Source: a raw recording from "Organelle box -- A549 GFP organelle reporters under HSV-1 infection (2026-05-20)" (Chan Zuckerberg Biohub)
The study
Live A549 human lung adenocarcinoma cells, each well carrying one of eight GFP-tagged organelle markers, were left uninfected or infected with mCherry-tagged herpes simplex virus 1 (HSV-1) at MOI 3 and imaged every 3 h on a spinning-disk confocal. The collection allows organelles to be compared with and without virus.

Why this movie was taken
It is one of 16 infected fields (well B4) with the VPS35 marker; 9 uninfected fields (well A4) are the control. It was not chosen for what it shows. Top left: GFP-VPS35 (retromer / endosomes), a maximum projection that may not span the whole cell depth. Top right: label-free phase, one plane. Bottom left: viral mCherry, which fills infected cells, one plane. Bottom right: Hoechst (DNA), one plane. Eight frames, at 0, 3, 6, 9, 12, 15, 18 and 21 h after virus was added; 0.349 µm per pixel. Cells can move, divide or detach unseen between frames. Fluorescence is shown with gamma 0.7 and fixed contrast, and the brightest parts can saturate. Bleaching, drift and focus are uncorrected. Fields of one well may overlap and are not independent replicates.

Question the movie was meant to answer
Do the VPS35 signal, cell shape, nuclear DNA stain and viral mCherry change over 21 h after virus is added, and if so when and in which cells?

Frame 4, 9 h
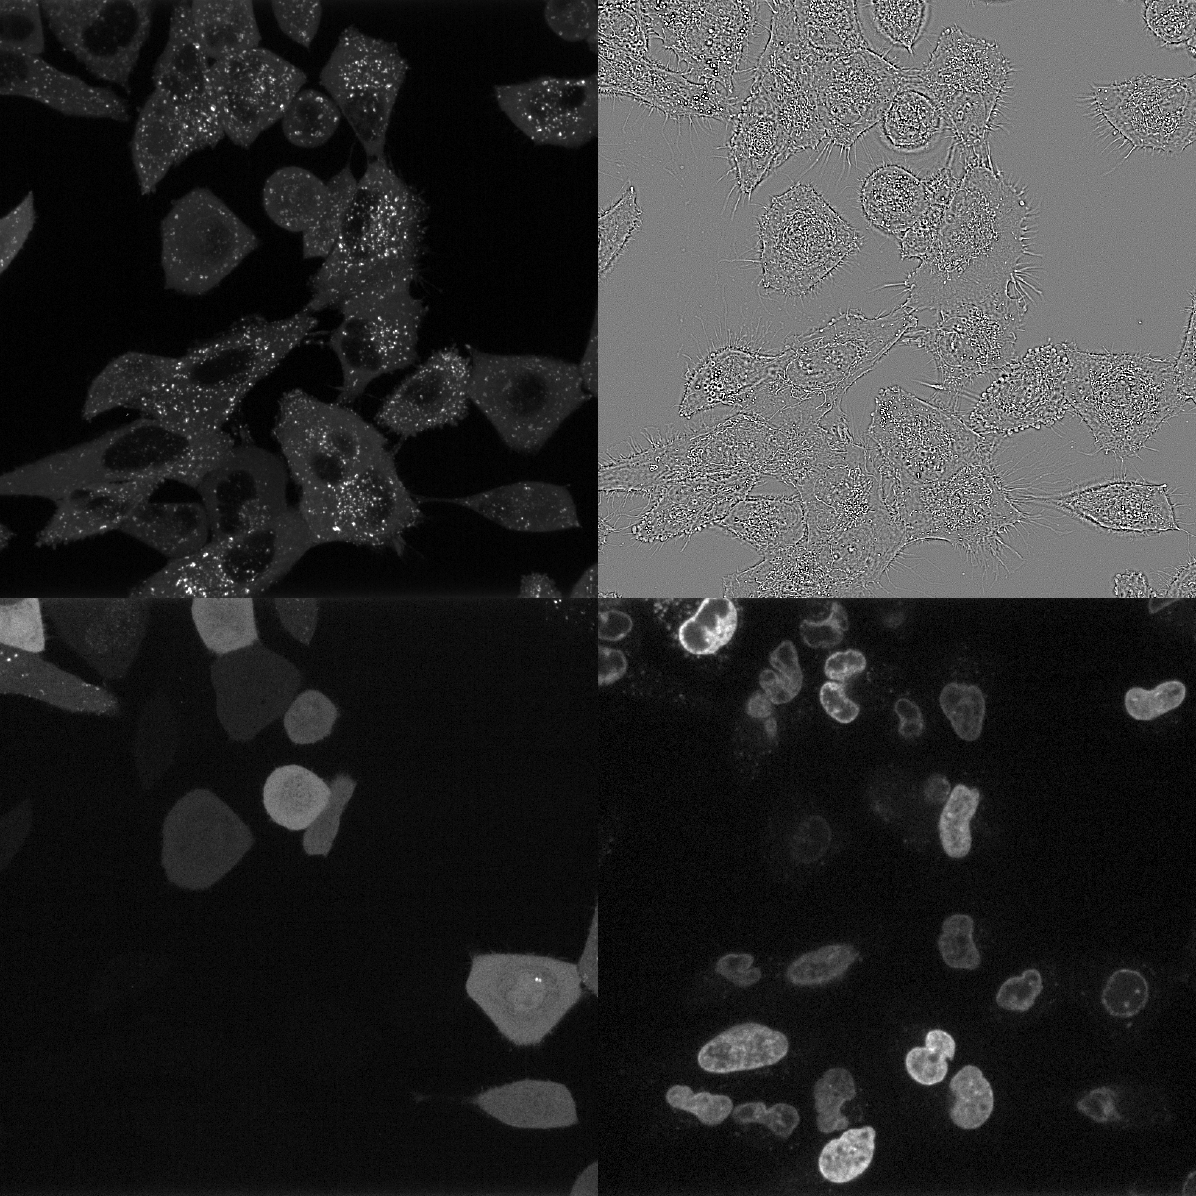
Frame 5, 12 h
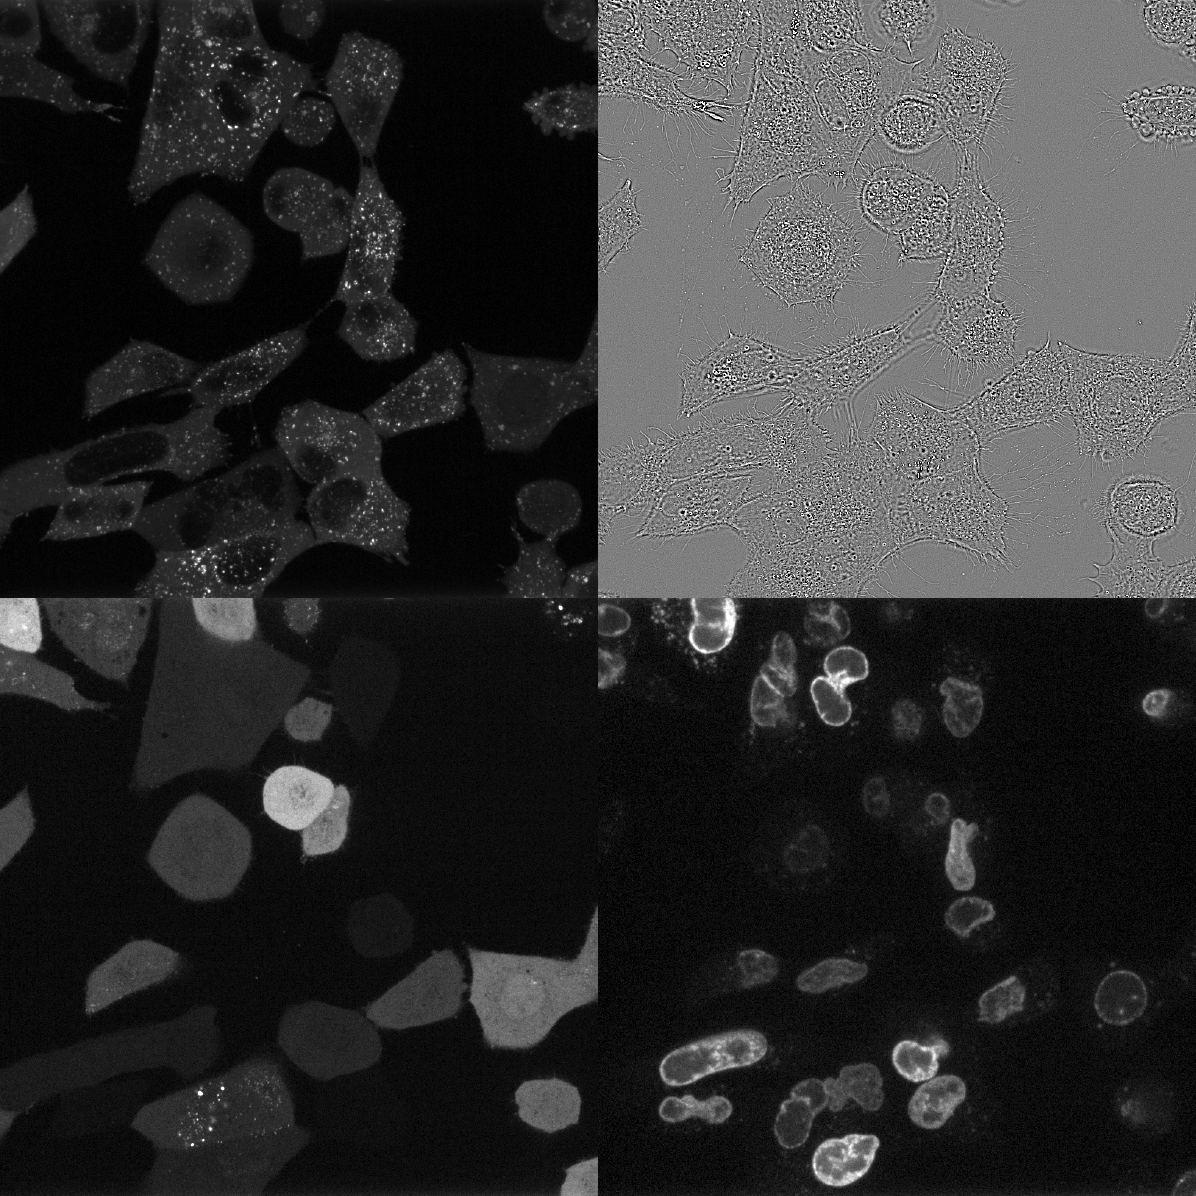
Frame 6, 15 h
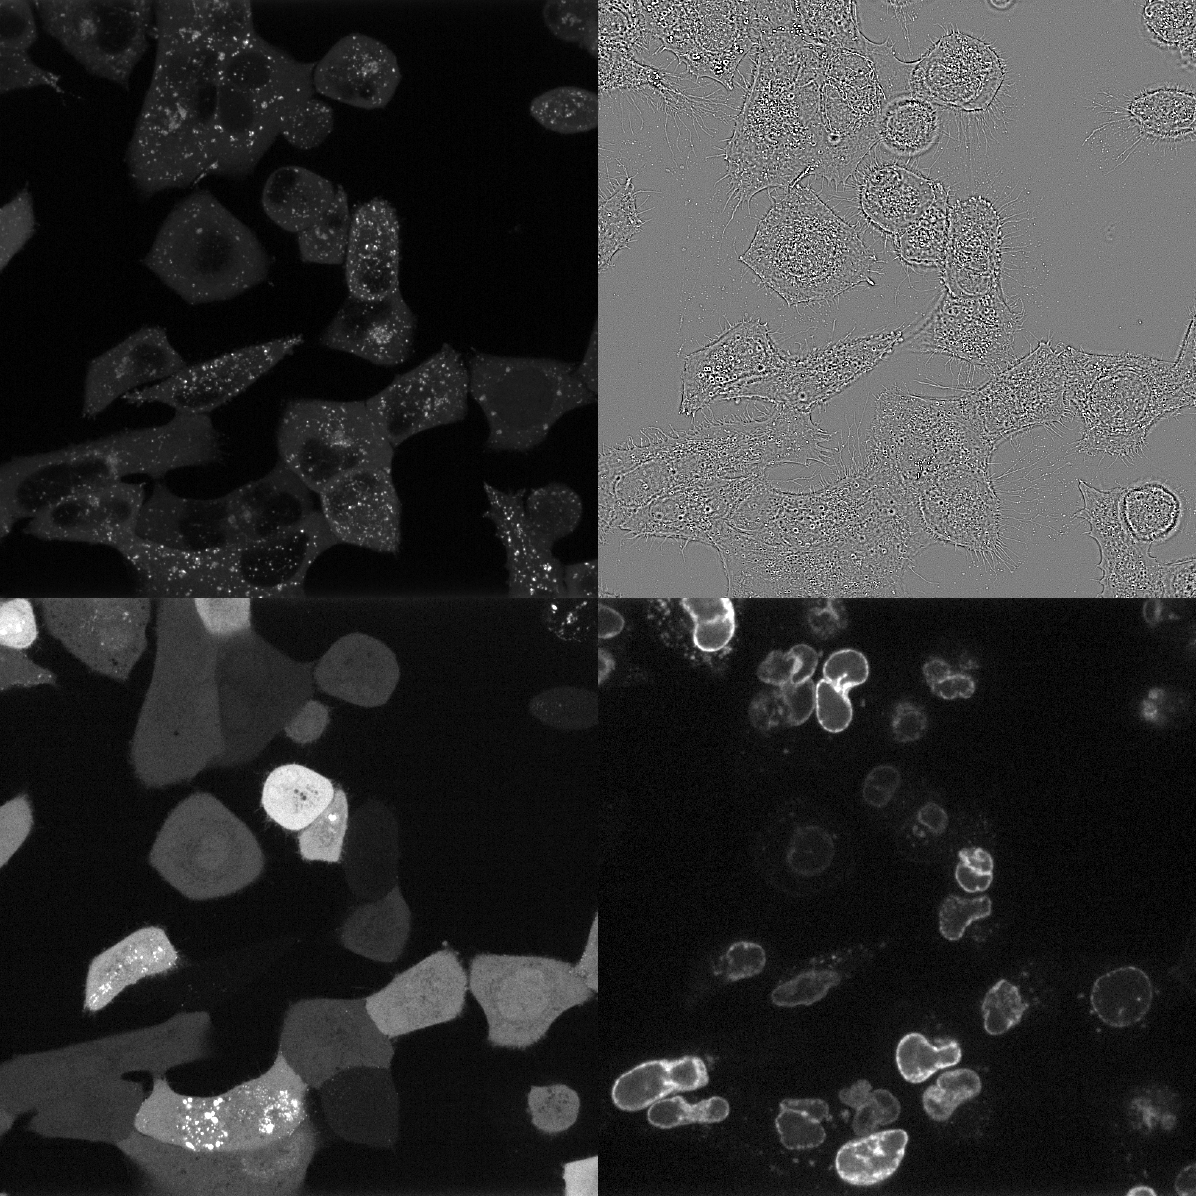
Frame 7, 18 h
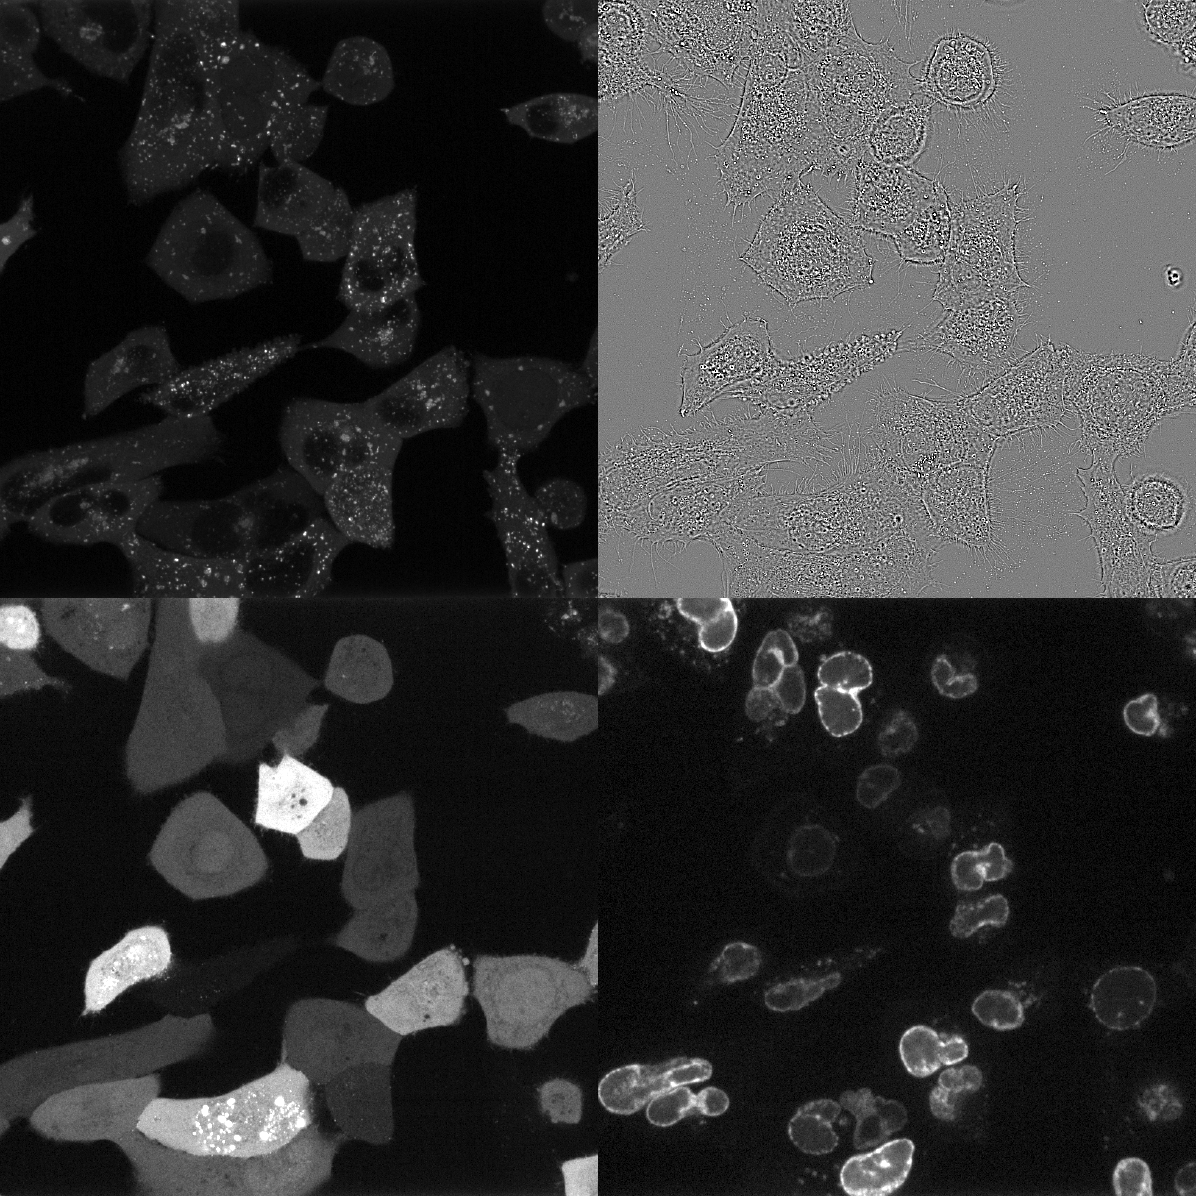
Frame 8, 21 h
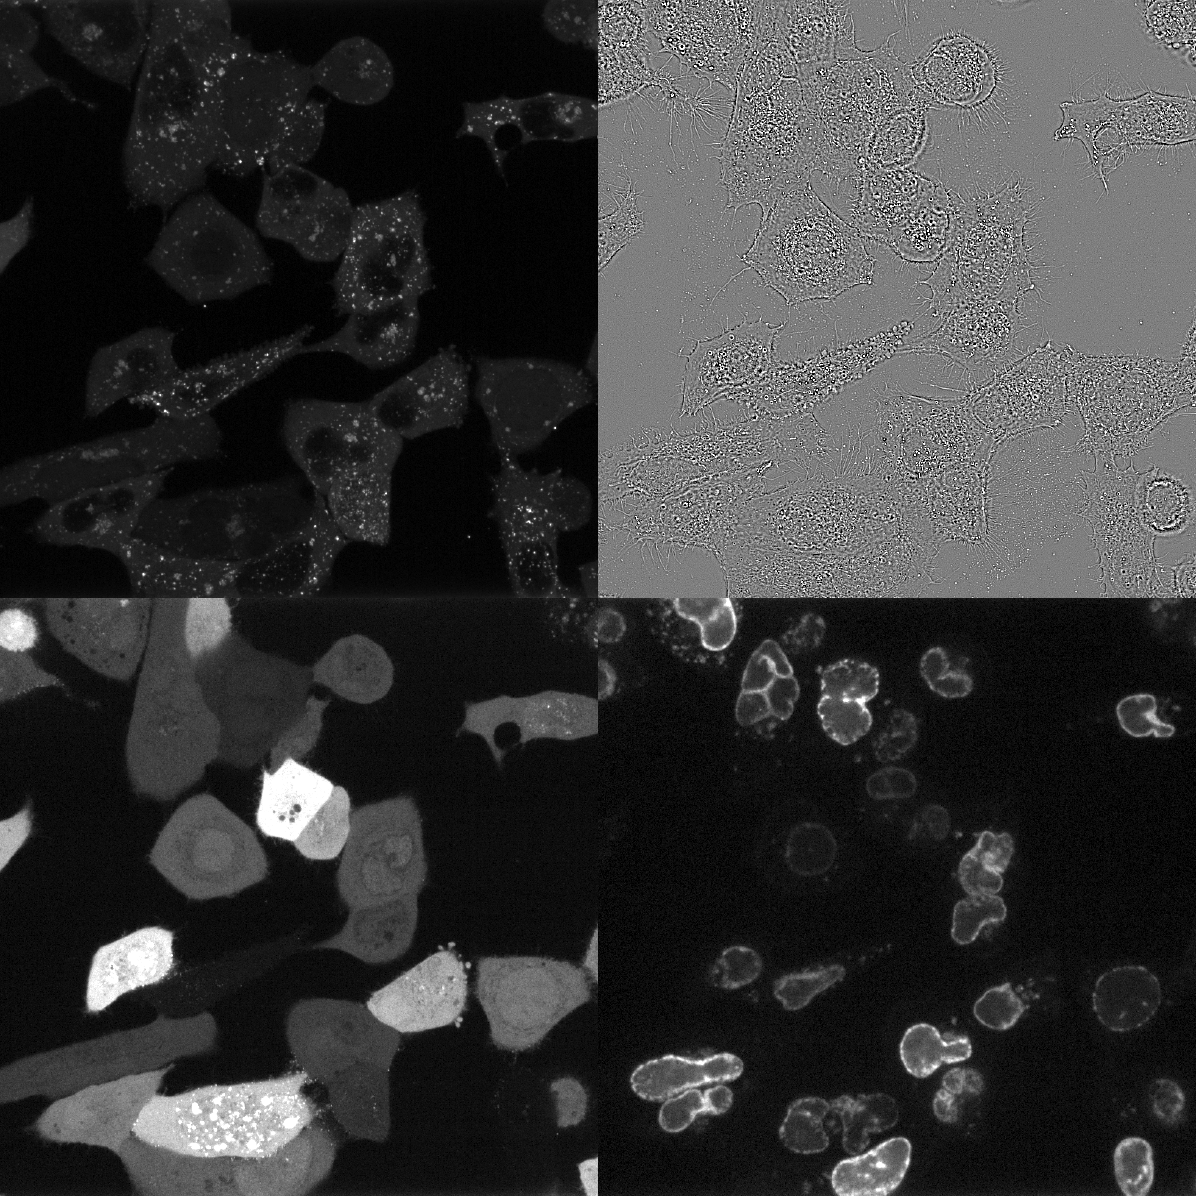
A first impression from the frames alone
VPS35 gathers into a hazy clump beside the nucleus in a growing number of infected cells. From 12 h several mCherry-positive cells form a compact juxtanuclear VPS35 haze that is distinct from the scattered puncta at 0 h, and more cells show it at 15-18 h. Early endosomes are reported to collect around juxtanuclear membranes in HSV-1-infected fibroblasts, so retromer endosomes may be joining a viral envelopment region. A microtubule-based collapse of endosomes or stacking of membranes in a thicker part of the cell could look the same. Whether retromer helps the virus there or is merely trapped is unknown.

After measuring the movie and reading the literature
Retromer condenses beside nucleus after herpes infection
In three filmed areas of one dish well, about four in ten lung-cell neighbourhoods showed the endosome-sorting protein VPS35 in fused clumps, often beside the nucleus, from 15 hours after herpes simplex virus was added, against about one in twenty without virus.

Not testable here: whether the clump is a viral envelopment site, whether retromer helps or is trapped, and what moves it. No Golgi, glycoprotein or centrosome marker is imaged, and each condition is one well.

What is seen: uninfected A549 cells carry VPS35 as separate puncta, sometimes denser beside the nucleus but still resolved. After viral mCherry appears, puncta thin out, and in many cells a fused hazy patch lies beside or between nuclei. Ten hand-picked cells in the main movie show this, mostly one to two frames after mCherry and clearly by 15 h.

The share of above-cytosol VPS35 in structures too broad to be puncta rises from 0.11-0.12 to 0.19-0.21 by 18 h in three of three infected fields and stays at 0.11-0.14 in three of three controls. Above the control 95th percentile are 20/48, 21/46 and 18/44 infected neighbourhoods at 15, 18 and 21 h, against 3/77, 4/82 and 5/87 controls. More than half of infected neighbourhoods do not pass. Shuffled crops gave 13/24 against 0/24, though background may have hinted at the group.

Could processing make it? Stacking two or three shifted copies of control puncta, to mimic projection, gives at most 0.15. Dimming with noise gives 0.15. Blurring by one pixel does reproduce the rise, but isolated puncta in infected fields are only slightly broader than in controls (0.81-0.83 against 0.74-0.78 px; blurred controls 1.5), so defocus is not the main cause. Denser central stacking needs z-slices to exclude. Matching for local cell cover keeps the difference, with few sparse controls; one area-matched bin does not separate by median.

Measurements against 'gathering': total punctate signal falls strongly, broad signal at 18 h is below its 0 h level in all three fields, mCherry level does not predict the patch, and two followed cells had discrete clusters beforehand. In its favour, broad signal rises from 9 to 15 h in all three fields while total signal falls or barely changes, though in two it then falls back. Loss of scattered puncta plus some local fusing is the reading I keep.

Nearest known: early endosomes gather at the juxtanuclear gC-rich compartment in HSV-1-infected fibroblasts (PMC7948757); VPS35 does so in murine cytomegalovirus infection (PMC11445146). What remains new is VPS35 in live HSV-1-infected A549 cells: an expected member of a known family. No paper accompanies the record. A Hoechst signal in some clumps is inconsistent, so aggregate or lysosomal material stays open.

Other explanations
1) Loss of scattered puncta unmasks a pre-existing central pool. For: total and broad signal fall from 0 h; C4, C7. Against: 9-15 h rise in 3/3 fields; dimming control puncta to 0.4x lowers the share (to 0.059-0.097). About 45% as a contributor, 20% alone.
2) Shape, crowding, thickness. At matched local cell cover, infected >=15 h versus all control times: <0.45, 10/20 vs 1/9; 0.45-0.6, 28/57 vs 1/13; 0.6-0.75, 17/39 vs 2/58; >0.75, 4/22 vs 24/478. By neighbourhood area, the 2500-3500 px bin does NOT separate by median (0.138 vs 0.143; 12/32 vs 1/8 pass), and control numbers there are tiny. Rounded uninfected cells could not be matched. About 10%.
3) Maximum projection stacking dots at different depths: overlaying 2 or 3 shifted copies of control puncta gives 0.121-0.137 or 0.129-0.151, short of 0.19-0.21. Denser stacking at the cell centre is not excluded without z-slices. About 10%.
4) Defocus. A sigma-1-px blur of control frames DOES reproduce the rise (0.25-0.28). But isolated puncta in infected fields at 18 h have half-width 0.81-0.83 px versus 0.74-0.78 in controls; blurred controls give 1.47-1.50. Puncta are slightly broader (about 0.07 px), so a small part could be focus or swelling. Under 5% as the cause.
5) Dimming plus noise raises the share to 0.143-0.152, a partial contribution.
6) Bleed-through or saturation: mCherry flat at clumps, nuclei dark in GFP, saturation falls. Under 5%.
7) GFP aggregate, autophagic or lysosomal material: faint Hoechst signal in clumps, 1.3-2.0x in B4_10 and B4_11 at 15-21 h, but 1.15-1.23x in B4_3 and 1.1-1.2x in controls. About 15%.
8) Microtubule or MTOC rearrangement: plausible mechanism, untested.

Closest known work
Nearest: PMC7948757 (opened). HSV-1 in human fibroblasts: Rab4a and EEA1 early endosomes, and lysosomes, gather at the juxtanuclear gC-rich compartment (stages 2-3) and spread again at stage 4. Same virus, compartment class and position. Different: no VPS35 in passages read, fibroblasts.
PMC11445146 (opened): VPS35 concentrates in the perinuclear pre-assembly compartment of murine CMV-infected fibroblasts. Different: betaherpesvirus, fixed mouse cells.
PMC9262197 (opened): more juxtanuclear vesicles in HSV-1-infected U2OS; vesicle type unknown.
PMC8066283 (opened): VPS35 overexpression lowers HSV-1 yield; no infection-induced redistribution in passages read.
PMC8262985 (opened, word search): endocytic network in HSV-1 envelopment; no match for retromer or VPS35.
Left as new: VPS35 itself, live, in HSV-1-infected A549 cells, with its time course and the concurrent loss of puncta.

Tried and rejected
Clump counts per field and per nucleus did not separate infected from control: dense resolved puncta in uninfected cells also pass, and counts even fall with infection. Dose-dependence on mCherry not found. mCherry enrichment in clumps not found. Hoechst signal in clumps inconsistent between fields. The share metric is blur-sensitive, so punctum width was checked. The area-matched bin at 2500-3500 px does not separate by median.

